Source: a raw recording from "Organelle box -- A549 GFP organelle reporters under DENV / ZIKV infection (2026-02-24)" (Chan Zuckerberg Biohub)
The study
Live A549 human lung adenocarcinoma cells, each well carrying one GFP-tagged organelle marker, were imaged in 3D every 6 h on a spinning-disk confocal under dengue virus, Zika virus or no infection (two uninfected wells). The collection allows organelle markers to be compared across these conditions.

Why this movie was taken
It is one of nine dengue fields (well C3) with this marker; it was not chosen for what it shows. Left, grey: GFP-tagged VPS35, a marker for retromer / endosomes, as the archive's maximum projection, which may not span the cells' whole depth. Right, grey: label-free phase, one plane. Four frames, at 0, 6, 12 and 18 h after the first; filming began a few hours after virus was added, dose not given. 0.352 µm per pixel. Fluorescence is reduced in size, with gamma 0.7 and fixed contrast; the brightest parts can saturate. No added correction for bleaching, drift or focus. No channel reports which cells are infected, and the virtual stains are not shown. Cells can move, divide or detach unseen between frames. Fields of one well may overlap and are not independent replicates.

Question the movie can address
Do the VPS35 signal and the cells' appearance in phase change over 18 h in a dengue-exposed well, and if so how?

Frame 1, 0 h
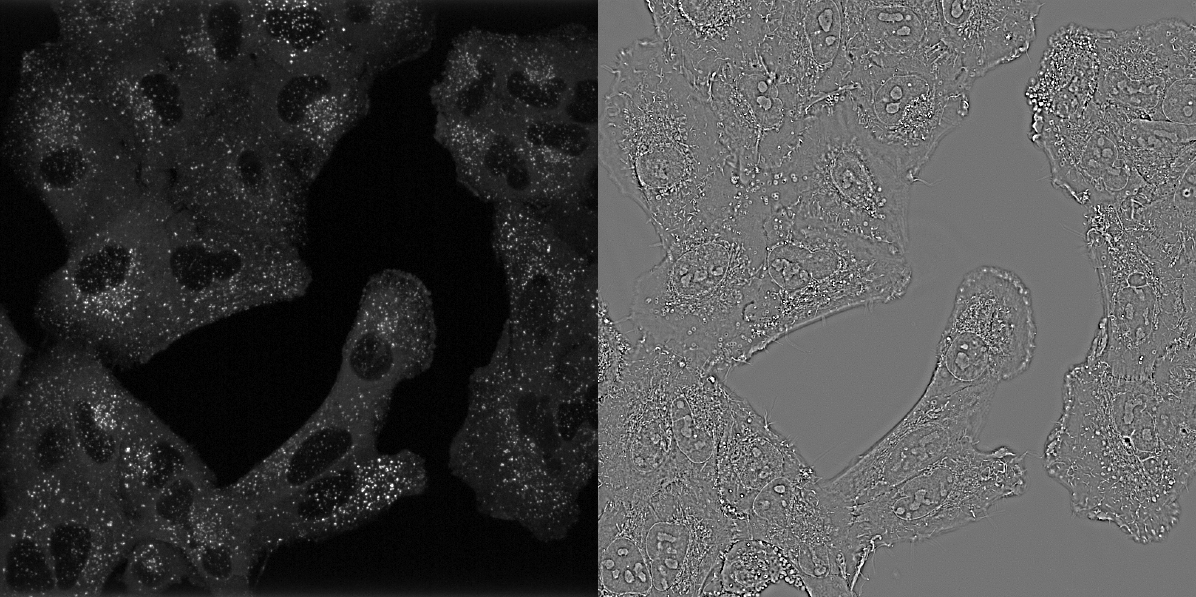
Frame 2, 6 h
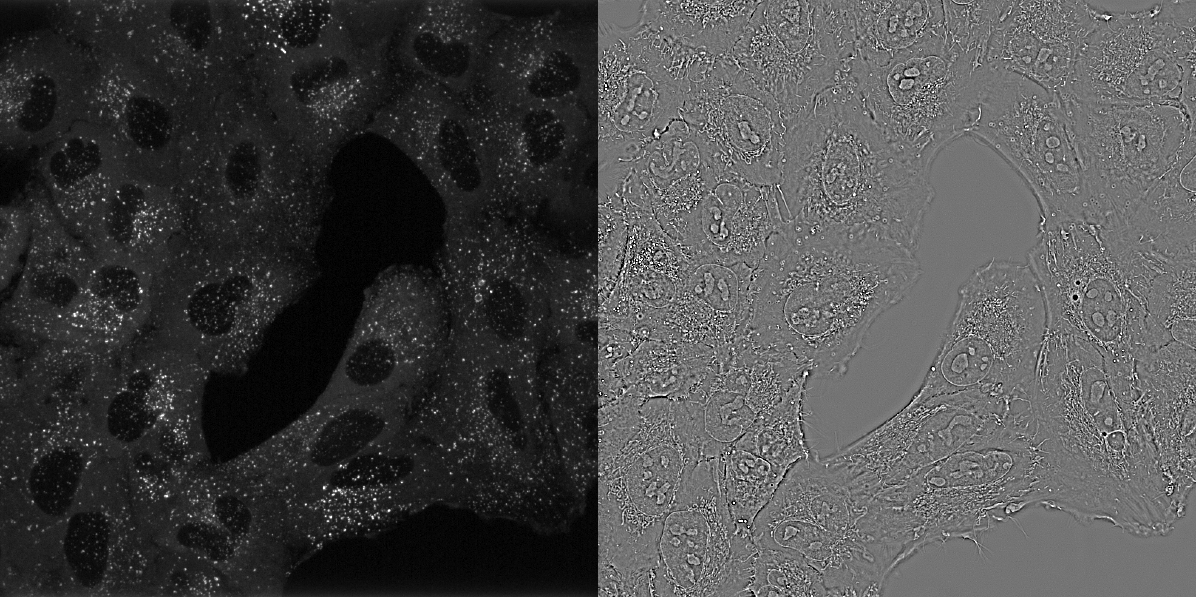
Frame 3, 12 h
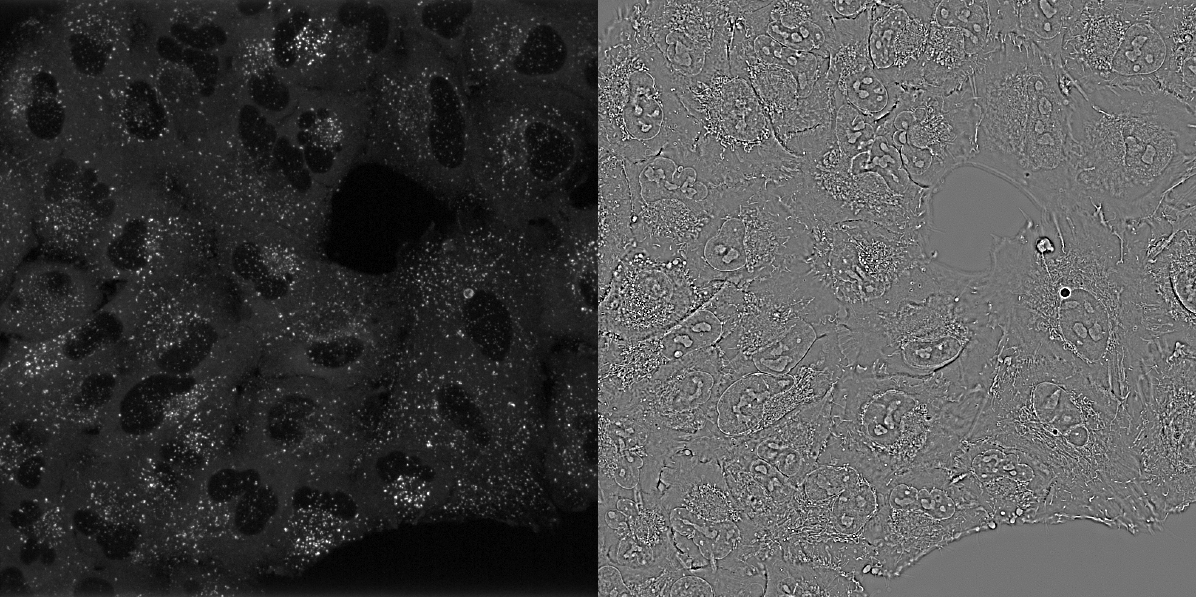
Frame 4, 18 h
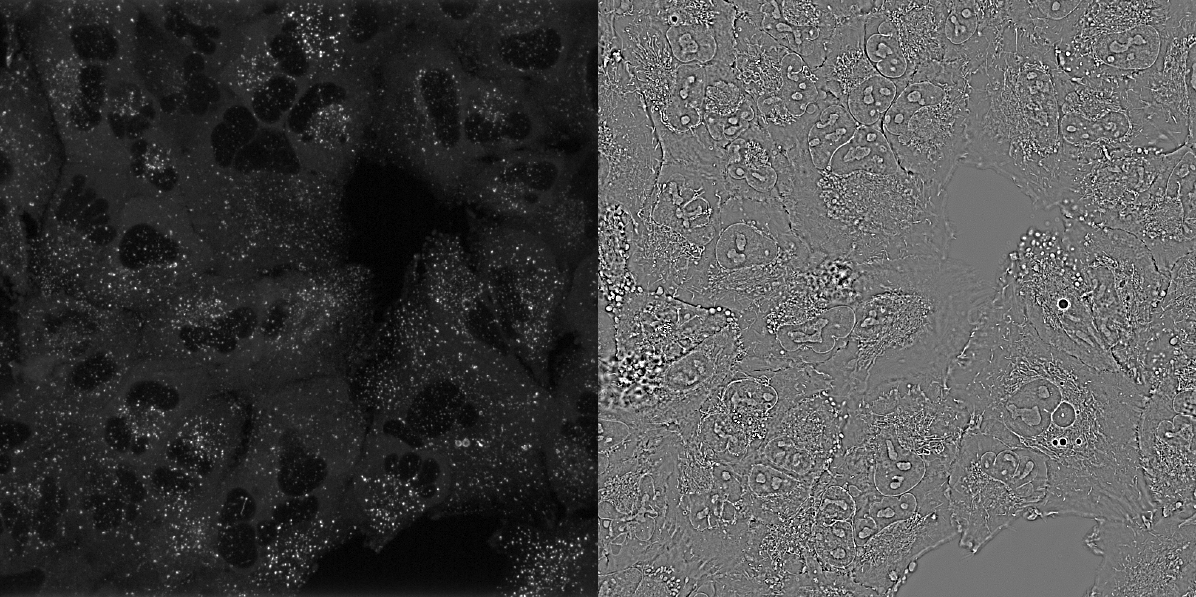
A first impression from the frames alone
Dark, round micrometre-scale bodies gain and lose VPS35 coats individually. Seen: VPS35 forms a ring around a dark phase body in one cell at 6 and 12 h. That body enlarges from about 2 to 3 µm while two bodies become one, and its ring is dimmer and patchy at 18 h. In the cell below, dark bodies with little VPS35 at 6 and 12 h are followed by two brightly ringed ones at 18 h. Known: retromer is recruited to endosomes and macropinosomes, normally for far less than many hours. Inference: a compartment of this size that keeps retromer through two samples 6 h apart may be stalled in maturation, or may be reloaded with retromer repeatedly. The opposite trends in the two cells argue against a field-wide focus or bleaching effect. Identity across 6 h intervals is unproven.

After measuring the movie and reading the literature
Some cell vacuoles wear a sorting-protein ring
In two neighbouring cells of one dengue-exposed well, round fluid-looking vacuoles about 1.4–3 µm wide carry a ring of the recycling protein VPS35 at some time points and little or none at others, but snapshots 6 h apart cannot show whether these are the same vacuoles, and nothing ties this to dengue.

What cannot be tested comes first: with frames 6 h apart, one phase plane and a projection, the movie cannot show that any vacuole is the same one from frame to frame, nor why its coat differs. 

VPS35 belongs to retromer, a coat that retrieves membrane proteins from endosomes and usually appears as small puncta. In two neighbouring cells it also lines round phase-dark bodies. Of 10 sightings, 5 have a clear ring, none matched by 200 identically searched nearby positions: two at 6 h and one at 12 h in the upper cell, two at 18 h in the lower. The rest are weaker. The upper cell's 18 h body, the same 3.0 µm as at 12 h, is dimmer and patchy and beats chance only marginally (7/200). The lower cell has no detectable ring at 0 or 6 h, a weak one at 12 h, and a third body at 18 h with a one-sided patch. Surrounding puncta and cytosol are steady, so bleaching or field-wide defocus is unlikely.

The projection could have produced part of this. The upper body's centre is well above cytosol at 12 h but below it at 18 h, as if coated caps had left the imaged depth. Nor does simple fusion fit: the two 6 h bodies hold about a third of the 12 h volume (inferred from a check diameters).

The best explanation is macropinosome-like vacuoles or swollen endosomes at different stages, persisting or succeeding each other. They are far darker than background, whereas nucleoli are slightly brighter, which argues against lipid without excluding it; a bare dark body in the same movie shows that darkness alone does not create a ring. Stalled maturation or reloading is untested.

Clear hollow rings appear in 0 of 5 other movies. Yet an uninfected field has two dark bodies with VPS35 signal above chance, brightest over the centre, and a nearby body without it 6 h later; a Zika field has one partial ring. The second dengue field has no clear ring. With no infection marker, no link to dengue is supported.

The record has no paper. The nearest result I opened places VPS35 on macropinosome tubule domains; VPS35 on very large bacterial vacuoles is also published. What remains is a small live example of full rims in undrugged cells. Imaging every minute in full z with dextran and LAMP1, counted blind across all wells, would settle persistence.

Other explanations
1. Turnover: unrelated vacuoles in each frame. For: 6 h gaps; counts 2 to 1 and 1 to 3; volume mismatch. Against: similar perinuclear place, and equal 2.97 µm size at 12 and 18 h in the upper cell. About 0.5 for the two cells' change taken together; this overlaps the best explanation, since it says only that the vacuoles are successive.
2. Projection depth causes the 18 h dimming. For: centre 0.63x cytosol at 18 h against 3.6x at 12 h. Against: rim uneven and dimmer while nearby puncta hold. About 0.35 for the upper cell; it does not explain the late rings in the lower cell by itself, although a body moving into range could, about 0.2.
3. Lipid droplets. Against: dark phase and a protein rim; strong objects in processed phase can invert, so not excluded. About 0.08.
4. Optical ring. Against: the bare dark body in the same movie. Below 0.03.
5. Dengue. Against: no clear ring in the second DENV field; VPS35-associated dark bodies in an uninfected well; no infection marker. About 0.05.
6. Swelling from imaging or from the tagged protein. Not testable here; about 0.1.

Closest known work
Nearest opened: PMC8325962 (passages): VPS35 at tubulating macropinosome domains, fixed RPE-1. Same protein and plausibly the same organelle; differs in tubule domains rather than a whole rim, no hours-long series.
PMC5927470 (passages): VPS35 clusters at actin patches of large Coxiella vacuoles, 2–3 days, reversible on drug washout. Shows retromer on very large vacuoles; differs in pathogen vacuole, patches, fixed.
PMC4973667 (passages): macropinosome maturation and fusion with SNX3 and Rab7a, vaccinia; no VPS35 in passages read.
PMC13500832 (passages): drug-induced vacuoles enlarging over hours with EEA1 and Rab7; no VPS35 in passages read.
PMC8261248 (passages): review, macropinosomes fusing when maturation fails.
PMC9267113 (A549 vacuolation; abstract only) and PMC11599563 (hypotonic vacuoles growing for hours; abstract only).
Left as new: at most a live, label-free example of full VPS35 rims on large vacuoles in undrugged cells at 6 h sampling.

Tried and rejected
Bleaching and field-wide defocus. Chance alignment of puncta: rejected for 5 rings with a matched null, not rejected for the lower cell at 0 and 6 h and marginal for the upper at 18 h. First null discarded as unmatched. I first took the uninfected 1.78 µm body as bare (1.33); the recentred test gives 2.69 with a bright centre, so it is no longer used as a bare control. A bright score in ZIKV_8 6 h (5.33) is rounded debris against empty background. Strict dark-body detector missed a touching pair and was relaxed. GFP-only ring counts are dominated by puncta density. The VPS35 and dengue search returned no direct report among its abstracts.

